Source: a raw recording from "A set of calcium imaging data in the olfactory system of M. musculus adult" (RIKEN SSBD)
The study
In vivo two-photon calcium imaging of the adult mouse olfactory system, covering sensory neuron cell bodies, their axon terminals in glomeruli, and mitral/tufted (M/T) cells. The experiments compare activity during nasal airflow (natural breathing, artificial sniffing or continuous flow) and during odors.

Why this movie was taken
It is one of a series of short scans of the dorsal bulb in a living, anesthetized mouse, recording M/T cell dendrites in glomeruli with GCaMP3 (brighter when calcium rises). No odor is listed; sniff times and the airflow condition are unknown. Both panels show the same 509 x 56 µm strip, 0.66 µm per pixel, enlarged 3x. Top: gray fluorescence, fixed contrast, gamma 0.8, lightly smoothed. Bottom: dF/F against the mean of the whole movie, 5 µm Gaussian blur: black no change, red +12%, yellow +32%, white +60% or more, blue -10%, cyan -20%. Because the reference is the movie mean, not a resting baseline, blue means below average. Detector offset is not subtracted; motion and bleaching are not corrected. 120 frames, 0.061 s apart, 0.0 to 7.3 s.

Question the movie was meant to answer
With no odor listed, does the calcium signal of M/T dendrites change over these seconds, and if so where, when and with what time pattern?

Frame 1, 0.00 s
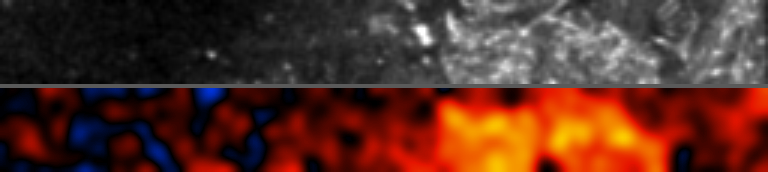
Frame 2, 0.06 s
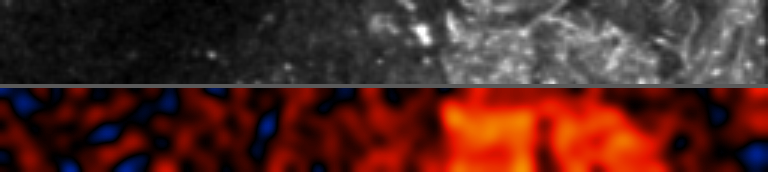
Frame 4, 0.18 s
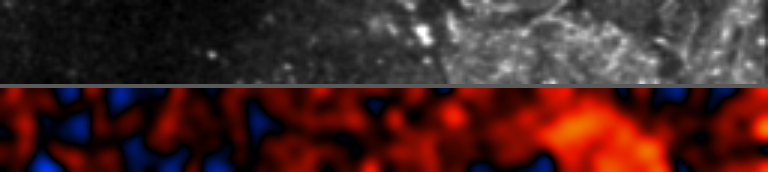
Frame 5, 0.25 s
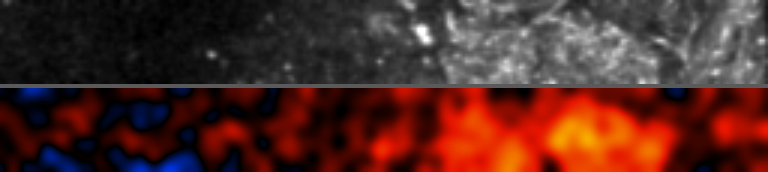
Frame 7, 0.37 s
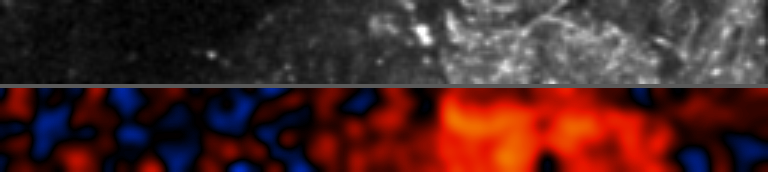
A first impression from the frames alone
One tuft pulses at about 2.7 Hz beside a tuft that does not, with a sharp border between them. Frames: the first tuft swings as a block with straight borders (high at 1.04, 1.41-1.47, 1.84, 3.31 and 6.87 s; low at 2.09, 2.45, 2.76, 4.54 and 6.01 s). The neighbour's kymograph has no matching strong beat. My notes count 20 peaks, 0.36 ± 0.04 s apart. Established: M/T cells of one glomerulus share receptor-specific input, many follow the sniff without odor, and glomeruli differ in airflow sensitivity. Inference: probably one airflow-sensitive glomerulus next to a weakly sensitive one. No sniff record is available, and breathing-linked motion would share the rate.

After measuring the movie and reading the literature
One glomerulus beats near breathing rate, neighbour weakly
With no odor listed, one patch of nerve-cell dendrites in a mouse's olfactory bulb brightens and dims about 2.8 times a second while the patch touching it does so several times more weakly, which fits, but does not prove, glomeruli following breathing to different degrees.

In the mouse olfactory bulb, mitral and tufted cells send dendrites into glomeruli, each fed by one type of odor receptor. With no odor listed, does their calcium change, and separately in each glomerulus?

No breathing trace, imposed sniff rhythm, sensory-terminal imaging or calcium-insensitive channel exists, so the cause cannot be tested here. What is seen is one pair of tufts in one 7.3 s movie.

The middle tuft brightens and dims as a block: 20 peaks, 0.365 +/- 0.037 s apart, a sharp 2.77 Hz rhythm of about 8%. Only 5 of those 20 peaks have a partner in the touching tuft. That tuft's beat is 13% as strong (95% range 8-24%), though the share rose from 14% in the first half to 31% in the second. A beat of the first tuft's size, added artificially, stands out about 190-fold instead of 8.5-fold. The beat collapses over about 8 um at the seam. The weak tuft has its own slow changes, including a rise at 5.4 s. The first reader's count, timing and border are right; "does not" should be "several-fold more weakly".

Processing should not create this: the tufts are not clipped and both panels agree. Sideways motion cannot either: the measured jitter predicts under 0.1%. Focus change is harder to exclude. Contrast inside the beating tuft swings 5% with the rhythm, as dendrites brightening over haze would do, but so might axial movement; the neighbour and adjacent fibres lack a clear contrast swing. The bright spot beside the tuft is partly clipped, so I relied on its unclipped pixels, which are steady.

That the rhythm is breathing is inferred. The tissue jitters at 2.77 Hz, though its largest jitter is at 3.85 Hz, perhaps heartbeat. Three of three other movies beat locally at 2.70-2.86 Hz, one at another frame interval, and two of three show strong regions beside weak ones. Resting breathing in anesthetized mice is 2-4 Hz and M/T cells lock to it without odor (PMC7378796).

The best explanation is breathing-locked activity in one glomerulus beside a more weakly locked one (about 80%). Airflow on sensory neurons as the driver is likely (about 60%) but untested; background odor, centrifugal input or bursting entrained by input could contribute.

Nothing is new in kind. The record says the study compares breathing, artificial sniffing and continuous flow. The likely source, Iwata et al. 2017, could not be opened; a later paper cites it for airflow responses varying between glomeruli in sensory axons, and in M/T dendrites of about 80% (PMC13116878). Only this illustrated pair is left, probably from the same data.

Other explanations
1. Breathing motion or focus change, about 7%. For: jitter and T1 contrast share the rate. Against: measured lateral motion predicts <0.1%; T2 and the fibres touching T1 show no clear contrast beat. Axial motion was not measured directly and has no reference channel.
2. Intrinsic bursting in one glomerulus (external tufted cells), independent of breathing, about 7%. For: such cells burst and are entrained by input (PMC13116878). Against: nearly the same rate in 4 of 4 movies and in the jitter.
3. Breathing-timed background odor or centrifugal drive rather than airflow, about 20% as the main driver; not separable here. Nostril plugging and ambient odor both affected basal activity (PMC13116878). It changes the driver, not the sniff-locking.
4. Blood pulsation, about 3%. Against: 8% swings with a tuft-shaped border; the putative heart rhythm is another frequency.
5. T2 silent or unhealthy. Against: T2 swings up to about 25% with its own rise at 5.4 s.

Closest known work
Nearest opened: PMC7378796 (passages): odor-free sniff locking in anesthetized mice by two-photon GCaMP6f and patch; 90-100% of OSN glomeruli lock, and tufted cells lock more clearly than mitral in imaging. Same: rhythm, no odor, anesthesia. Differs: breathing was recorded; OSN terminals and somata, not M/T tufts; passages read do not compare adjoining glomeruli. Left as new: only this illustrated pair.
PMC13116878 (opened): glomerulus-specific basal activity partly driven by airflow. Differs: slow ratio maps, mainly awake, no per-breath beat.
Iwata et al. 2017 (no PMC copy found, not opened; known through PMC13116878): glomerulus-varying airflow responses in OSN axons and M/T dendrites; probably the same data.
PMC3610170 (passages): each breath evokes M/T transients in anesthetized GCaMP2 mice. Differs: mean 0.79 Hz, whole-bulb emphasis.
PMC6597857 (passages): clean-air inhalation responses in 22/231 superficial tufted cells and 0/89 mitral cells.

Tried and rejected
Lateral motion as cause: simulated shifts give <0.1% at the measured scale. Frame repeats: none. Alias or scan beat: rate stays near 2.8 Hz at another frame interval. Missed beat in T2: injection control. Real phase wave within T1: about 26 degrees, fits raster row timing. Bright spot as a steady reference: partly clipped, replaced by unclipped pixels. T3 phase lead as phase coding: p=0.01 uncorrected, one movie, not claimed. Dark-area amplitude maps: noise from dim pixels. First phase-map plot failed and was redone.
Could processing make it? The spatial smoothing and 5 um blur can only soften a border, and the whole-movie-mean reference rescales each pixel without adding rhythm; the beat is in the gray panel too, unclipped. Undone gamma and the unsubtracted offset make absolute percentages approximate. The movie is one short excerpt, so the strength ratio need not hold over time.

